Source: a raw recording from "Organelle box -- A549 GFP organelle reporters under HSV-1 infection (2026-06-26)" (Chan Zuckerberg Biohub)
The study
Live human lung adenocarcinoma A549 cells, each well carrying one GFP-tagged organelle marker, are left uninfected or infected with mCherry-tagged herpes simplex virus 1 (HSV-1) at MOI 3 and filmed by spinning-disk confocal.

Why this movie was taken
It is one of many fields in a collection for following organelles during infection; it was not chosen for what it shows. This is an infected well; uninfected wells (A2) are the control. Four panels of one field: top left, GFP-H2BC21 (chromatin), maximum projection that may not span the cells' whole depth; top right, label-free phase reconstructed from brightfield, one plane; bottom left, virus mCherry, which fills infected cells, one plane; bottom right, Hoechst (DNA), one plane. Seven frames, at 0, 3, 6, 9, 12, 15 and 18 h after virus was added. 0.352 µm per pixel. Contrast is fixed, fluorescence has gamma 0.7, and the brightest parts can saturate. No correction for bleaching, drift or focus. Cells can move, divide or detach unseen between frames. The '5' in the file name is probably a field number, which is unconfirmed.

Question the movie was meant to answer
Do chromatin and DNA signals, cell shape and viral mCherry change over 18 h after virus addition, and if so when and in which cells?

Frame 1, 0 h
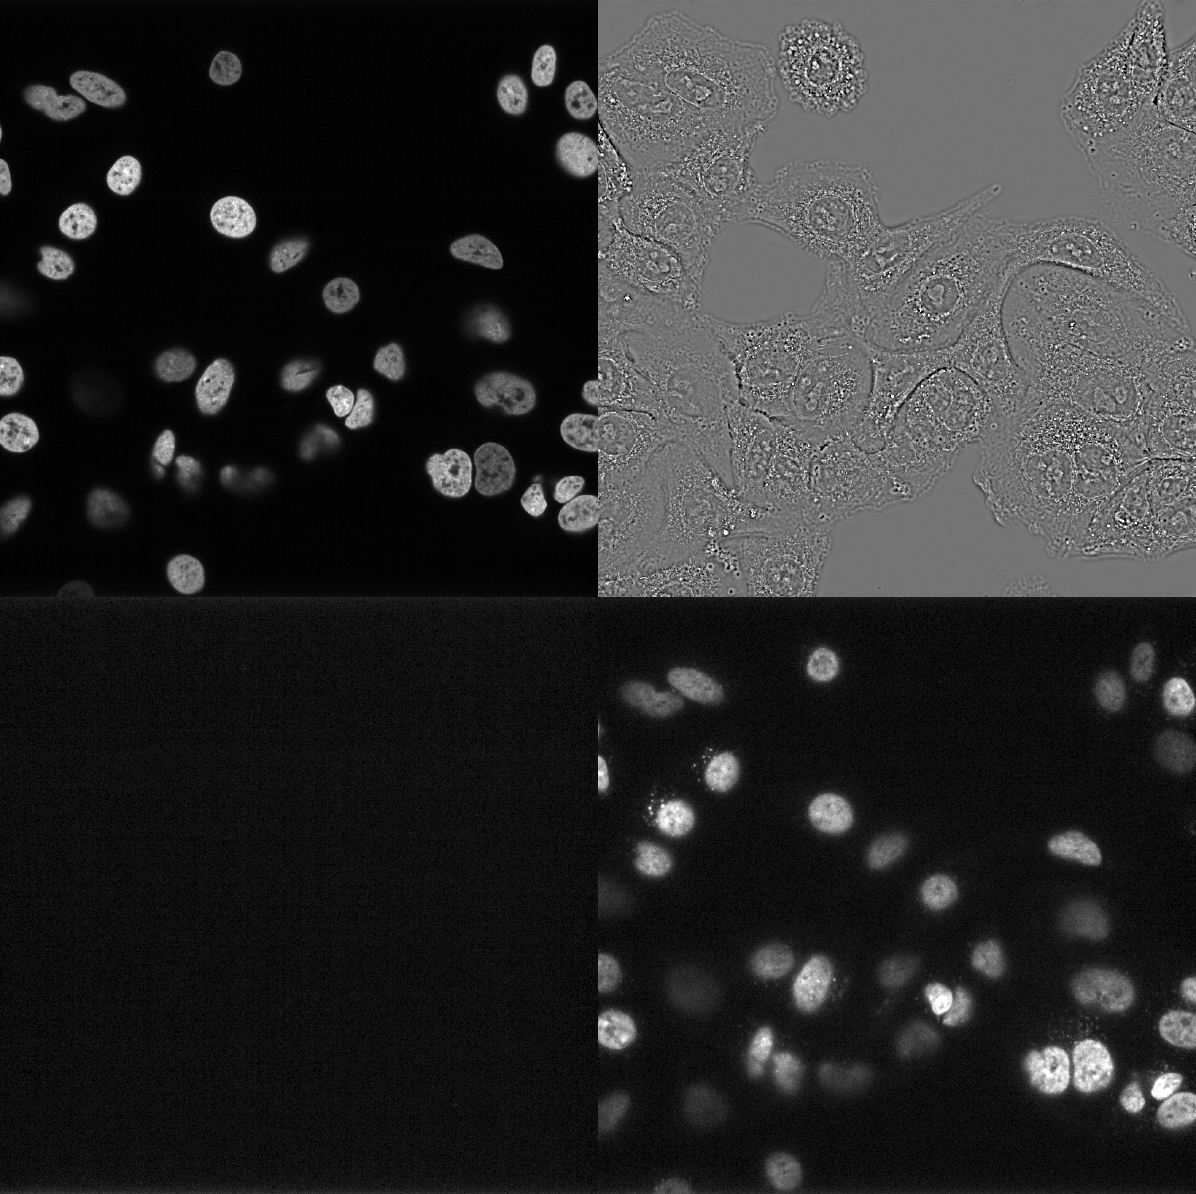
These A549 cells are epithelial-like lung carcinoma cells that spread on the substrate and join into islands. Each nucleus wraps its DNA around histones, including the GFP-tagged H2B (H2BC21), so GFP reports nucleosomal chromatin while Hoechst reports DNA itself. In other work, HSV-1 capsids travel along microtubules to nuclear pores and release their genome into the nucleus, where viral replication compartments grow and push host chromatin toward the nuclear edge. The experiment asks whether and when that remodelling accompanies viral mCherry and changes in cell shape. At MOI 3, about 95% of cells would be expected to receive at least one infectious particle if delivery is random.

At 0 h the cells show no sign of viral gene expression: mCherry is at background, as expected before incoming genomes have been expressed. Most cells are flat and in contact, with one rounded, granular cell lying apart. Chromatin fills the nuclei as a fine texture, interrupted by dark holes that are probably nucleoli, and no clear mitotic figure is visible. Two neighbouring nuclei have similarly strong Hoechst but unequal H2B-GFP, probably reflecting uneven reporter expression. Several nuclei are already lobed, closely paired or irregular, so such shapes cannot later be credited to infection. Hoechst puncta beside some nuclei are probably dye held in cytoplasmic vesicles.

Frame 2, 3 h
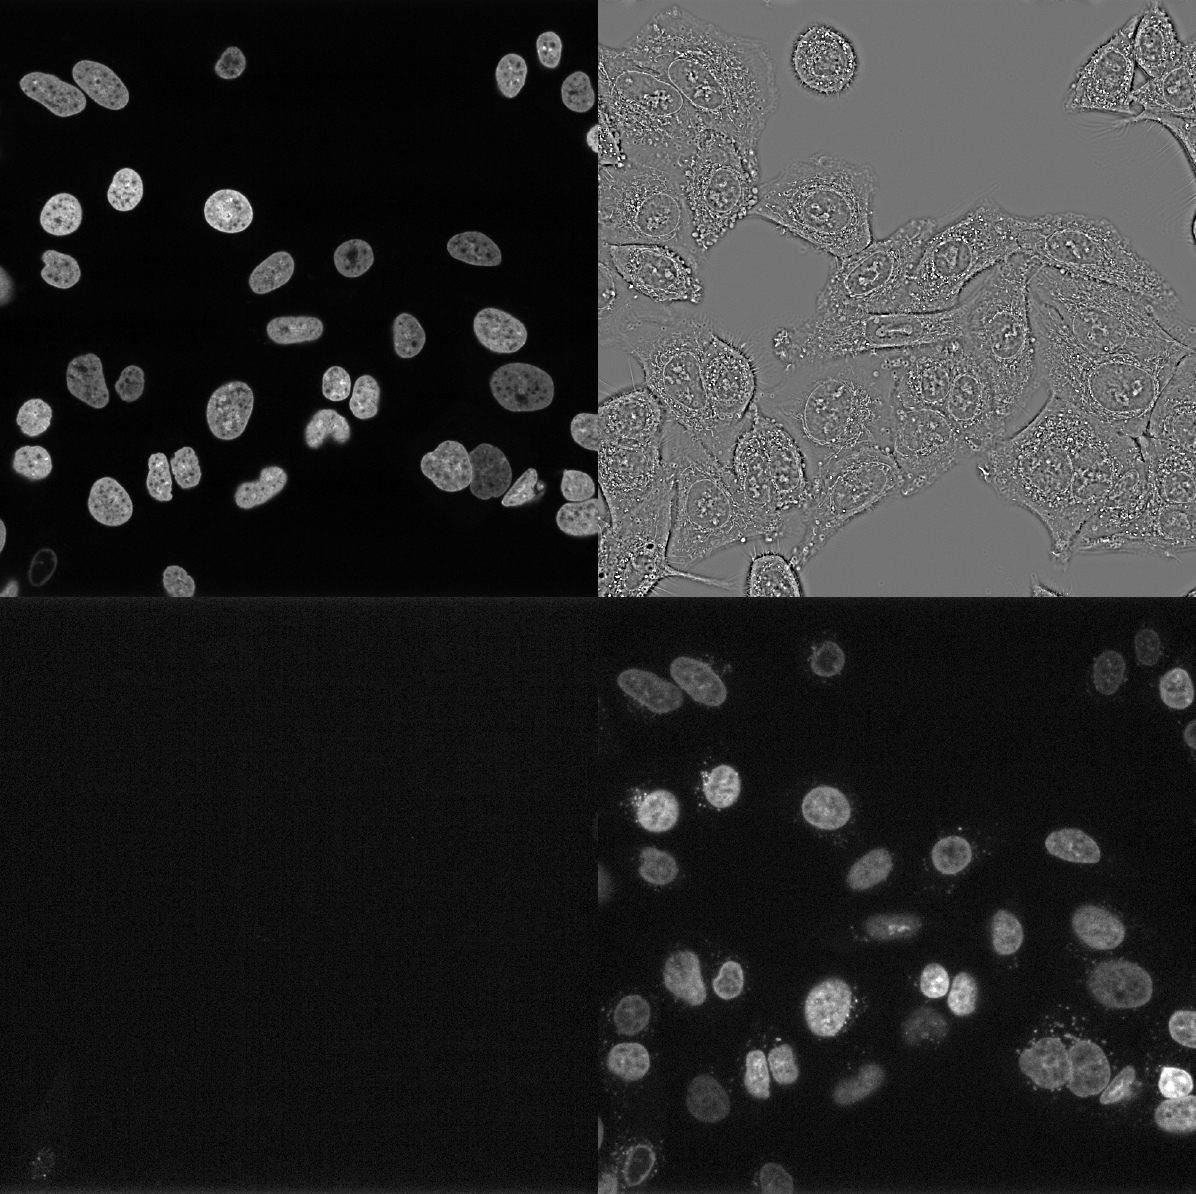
One cell at the lower left edge is already well ahead of the rest. Its nucleus has lost most interior H2B-GFP, and both H2B and Hoechst now outline its rim, while weak, punctate mCherry marks the same place. Viral gene expression has probably begun there, with a replication compartment pushing host chromatin outward. In Vero cells, small compartments merge into a larger one at around 4 h (PMC6832731), so this is early; a dying or unusually heavily infected cell remains possible, and its identity at 0 h is unclear.

The isolated round cell is probably next. In the single Hoechst plane its nucleus has changed from filled to a ring, with the centre at about half the rim's brightness, lower than in any uninfected nucleus measured at this time, while its mCherry is not distinguishable from background. Remodelling may therefore start before this reporter can be detected.

Many other nuclei show small, round chromatin-poor holes and a sharper rim. Uninfected A2 nuclei have holes at a similar density (about 4–5 per 100 µm²), and many nuclei here have simply come into better focus, so these holes are not evidence of infection and are probably nucleoli and ordinary chromatin texture. The cells remain attached and motile: they have rearranged, narrowing some contacts and opening gaps.

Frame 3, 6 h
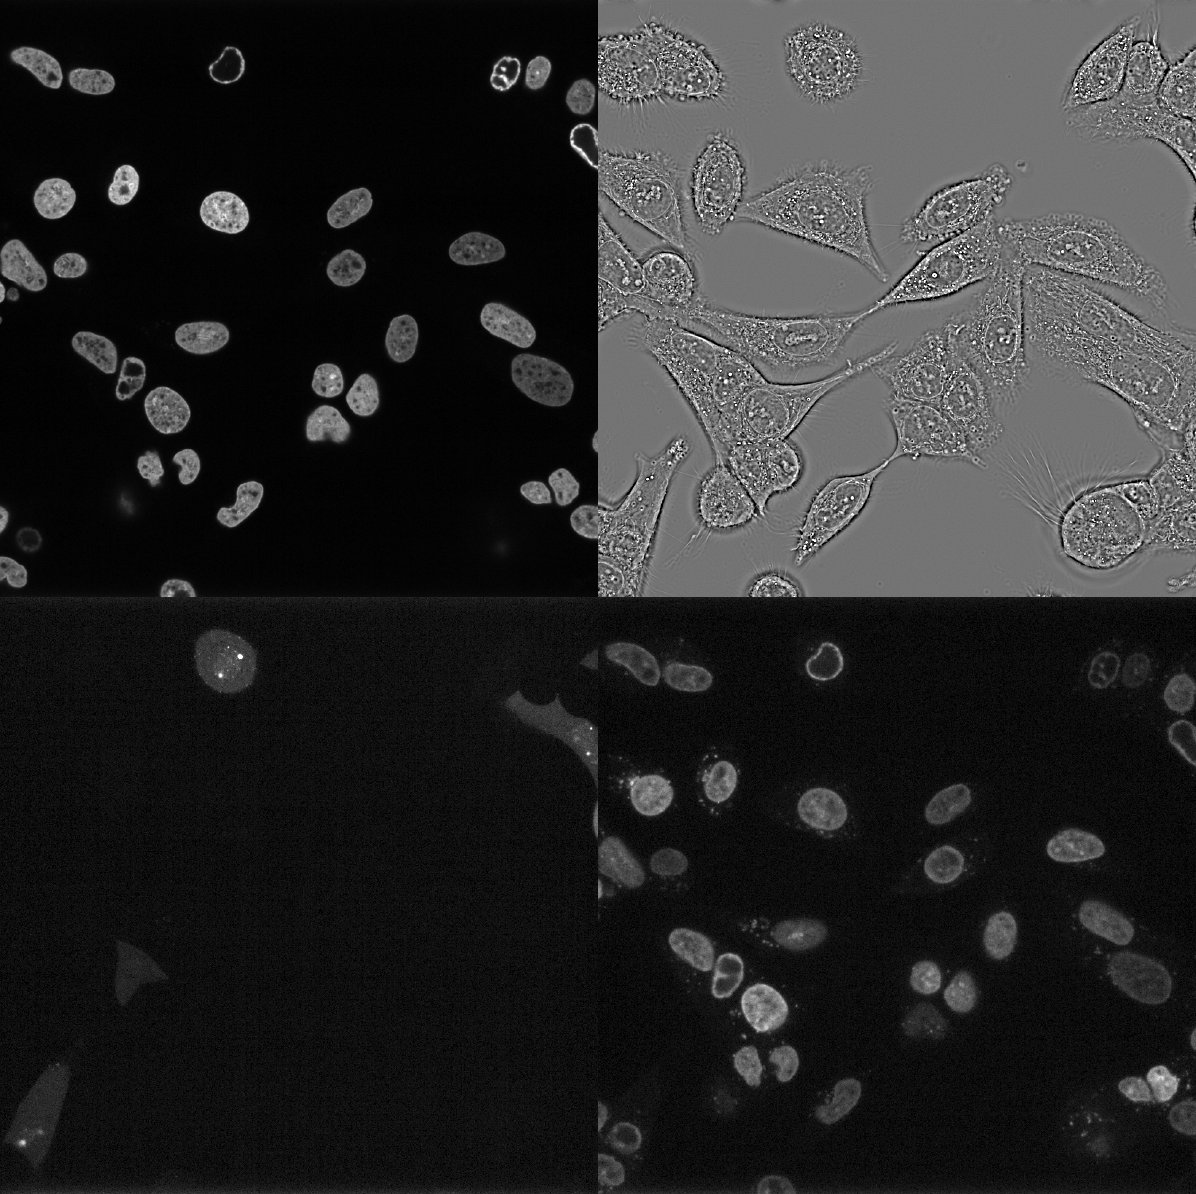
HSV-1 has now taken over several nuclei, and the cells are out of step with each other. In the isolated round cell and one at the upper right edge, H2B and Hoechst now form only a thin rim. A left-side nucleus has opened two large voids separated by a chromatin bridge. All three cells now carry mCherry, so expanding replication compartments are probably pushing host chromatin outward. A nucleus near the upper right corner is similarly partitioned, and an oval cell at the upper left has opened two smaller round voids; both cells carry only a trace of mCherry, just above background. Large-scale remodelling and detectable reporter therefore appear within the same 3 h step in these cells, and their order cannot be resolved.

The early lower-left cell, probably the same one, is now mCherry-filled and still spread, making viral expression likelier than death. Most mCherry-negative nuclei remain filled, with the same small holes as uninfected nuclei.

Many cells are retracting and losing neighbours, including mCherry-negative ones. Two have rounded, one trailing long retraction fibres, and their nuclei have probably risen out of the imaged depth. Uninfected A2 cells stay spread over this time and round mainly to divide, so an early effect of infection is favoured over general stress, though mitotic rounding of these two is not excluded.

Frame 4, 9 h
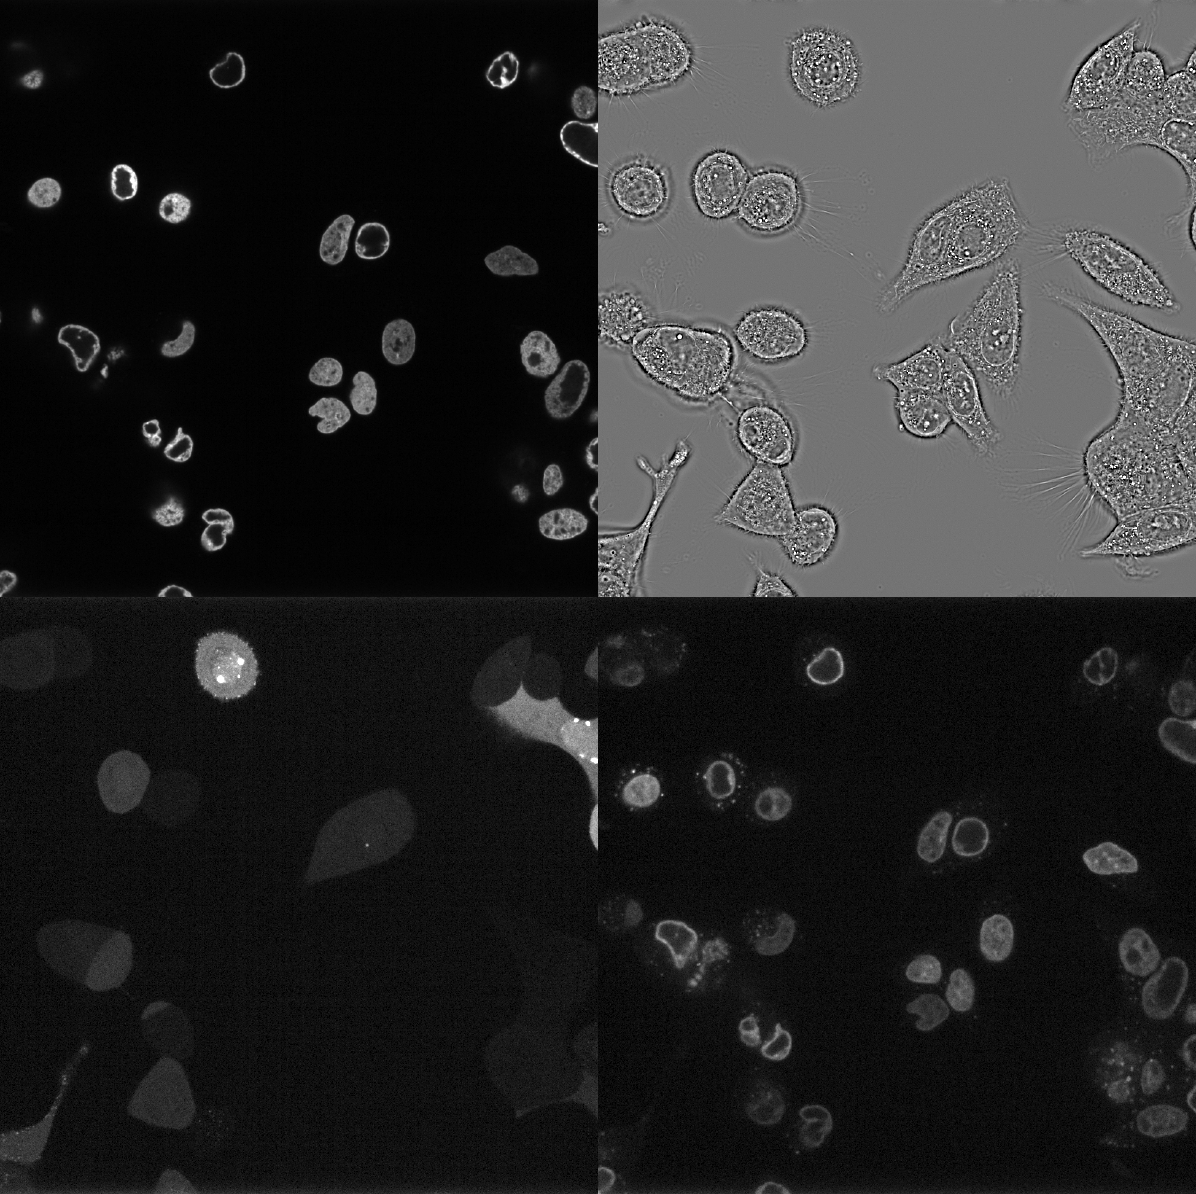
Viral expression is now detectable in many cells rather than a few, and HSV-1 is hollowing out their nuclei. Because most cells should have met virus at the start, this probably reflects asynchronous first infections more than spread from cell to cell. Among the left-hand cells and along the right edge, H2B and Hoechst have withdrawn together to the nuclear rim or into bridges between voids, so the host chromatin itself is being displaced, probably by replication compartments. Most of these cells now carry weak mCherry, while the isolated round cell, ahead by hours, has brightened strongly, with larger foci over its emptied nucleus. The partitioned upper-right cell, barely positive at 6 h, is now clearly but still weakly mCherry-positive, so a strongly remodelled nucleus can go with little reporter.

Most left-hand cells have rounded and lost their broad contacts, probably as infection weakens adhesion and the cytoskeleton; cells now cover about half the field, down from about three-quarters at 0 h, whereas uninfected A2 cells gain area. Yet some rounded cells with filled nuclei lack mCherry, so pre-reporter infection or stress remains possible. The central cluster stays attached, mCherry-negative and chromatin-filled.

Above it, one emptied and one filled nucleus share a single outline and even mCherry. At 6 h these nuclei probably lay in two neighbouring cells with separate outlines and no mCherry, so the cells have probably fused, although overlap is not excluded.

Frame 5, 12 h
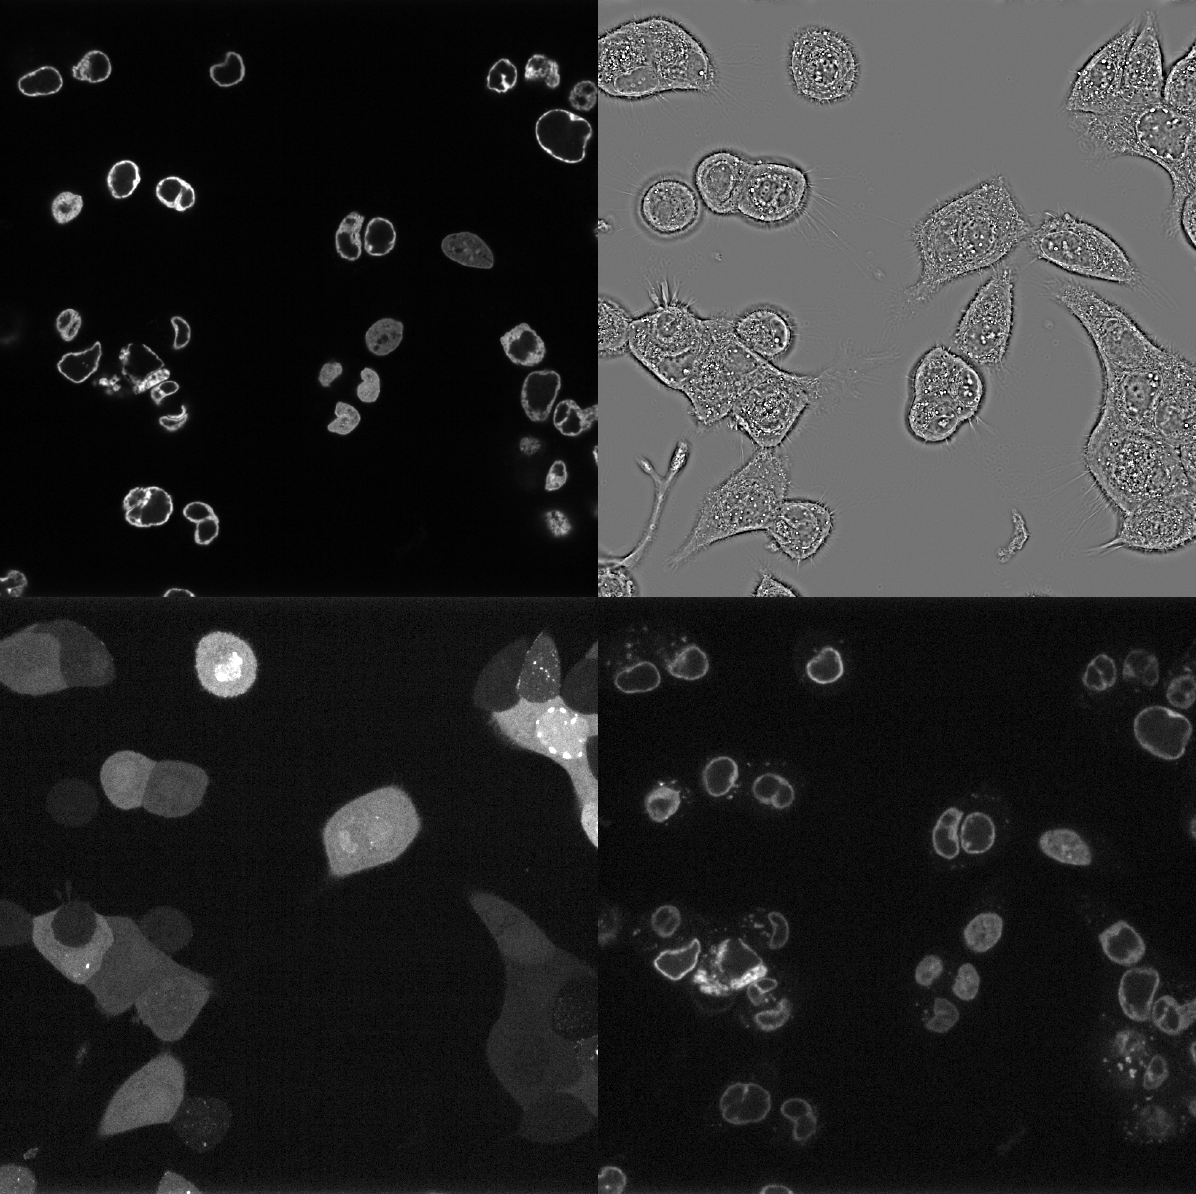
HSV-1 now controls most nuclei in the field. In the rounded pair, the triangular lower-left cell and the right-hand island, filled or partly holed nuclei have become rims, some crossed by bridges, as mCherry rose, so replication compartments are probably enlarging and merging. The central spindle cell, the elongated cell beside it and the compact cluster below still have filled nuclei and no clear mCherry, though the cluster has drawn together.

In the two most advanced cells, mCherry foci have merged over the round cell's emptied nucleus and line the upper-right nucleus's rim, perhaps viral protein assemblies.

Several rounded left-hand cells have respread into a joined sheet, so their rounding was reversible and not simply failing adhesion. Sharp mCherry steps persist between neighbours there, arguing against widespread fusion. The upper-central pair of nuclei, both now hollowing, still share one body with no internal mCherry step. As they probably belonged to separate cells at 6 h, this favours a local fusion over a long-standing binucleate cell or overlap.

Clumped, Hoechst-bright chromatin in the sheet flanks a large, thin-rimmed void. It may be a dying cell, or an infected nucleus whose chromatin has been pushed into clumps as it expanded. The early lower-left cell's spread body is gone, leaving a branched, nearly mCherry-free process; it retracted, died or detached unseen.

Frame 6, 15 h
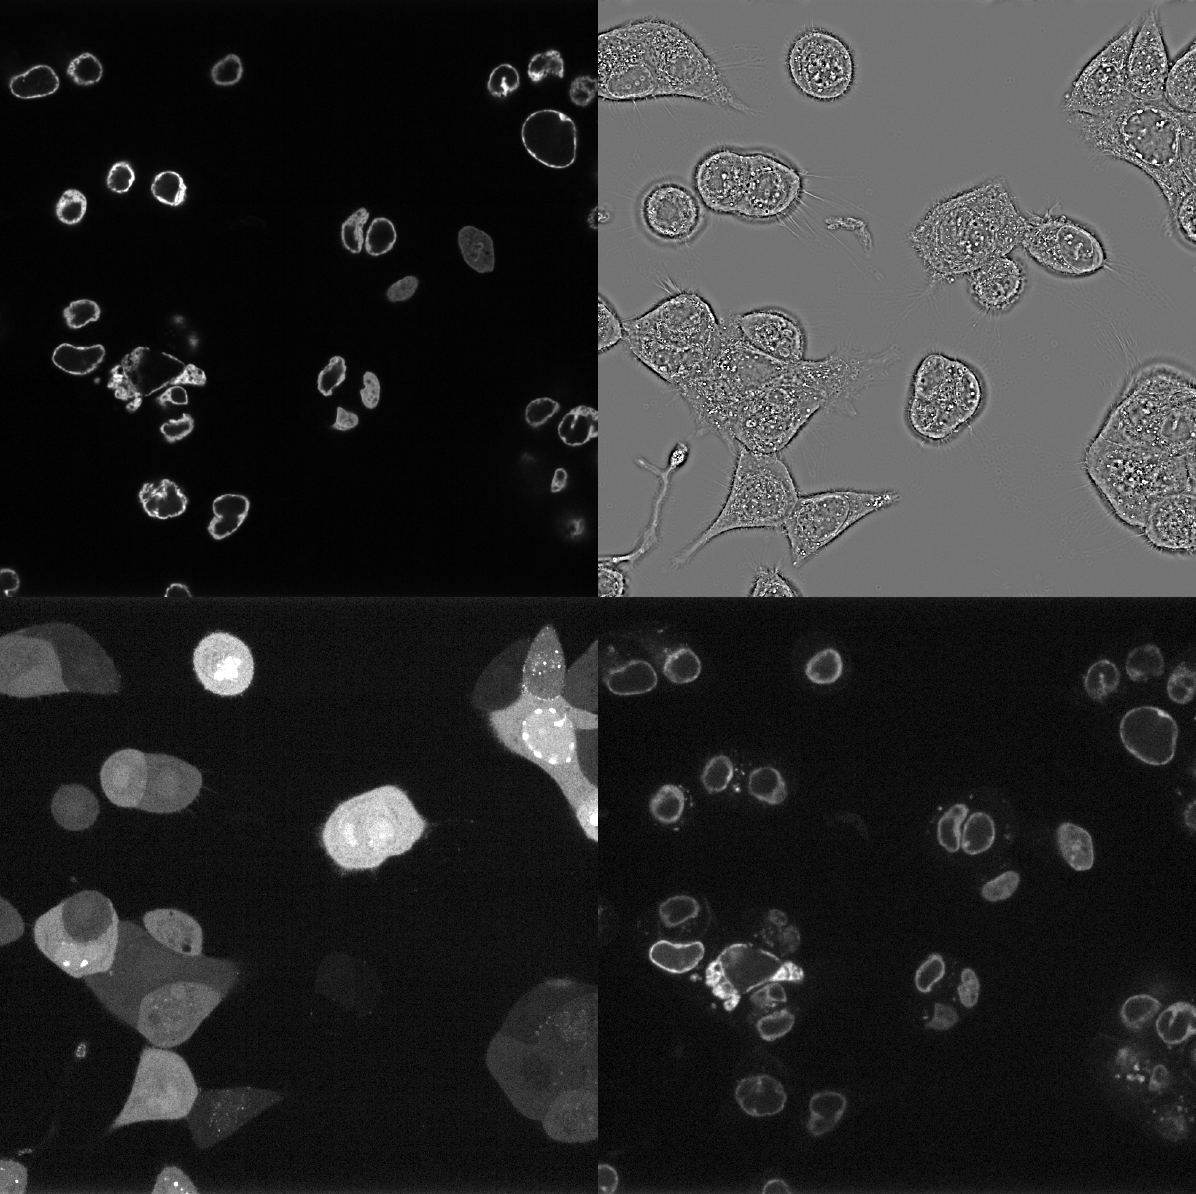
HSV-1 has now reached the late central cluster. Two of its three visible cells show faint mCherry for the first time. The brighter one's nucleus has cleared to a chromatin rim, while the fainter one's is still filled, so reporter can also be detectable before a nucleus empties; the third cell stays filled and at background. These cells may have started slowly or been infected by progeny from others; the timing fits either. The spindle cell has rounded against the binucleate cell, yet it and the elongated cell beside it keep filled nuclei and no clear mCherry.

Elsewhere infection is deepening. The binucleate cell has brightened sharply, with mCherry concentrated over both nuclei. In the rounded pair, the nucleus split by a bridge is now a single rim, as expected if replication compartments merged. The rounded cell beside them hollowed as its mCherry rose.

Shape still follows no single course: the right-hand island has pulled in its long upper extension, while a round lower-left cell has respread. The clumped chromatin persists around a large void within a still-spread sheet, and the surrounding cell has not lost mCherry, so if that cell is dying, it has neither leaked nor detached.

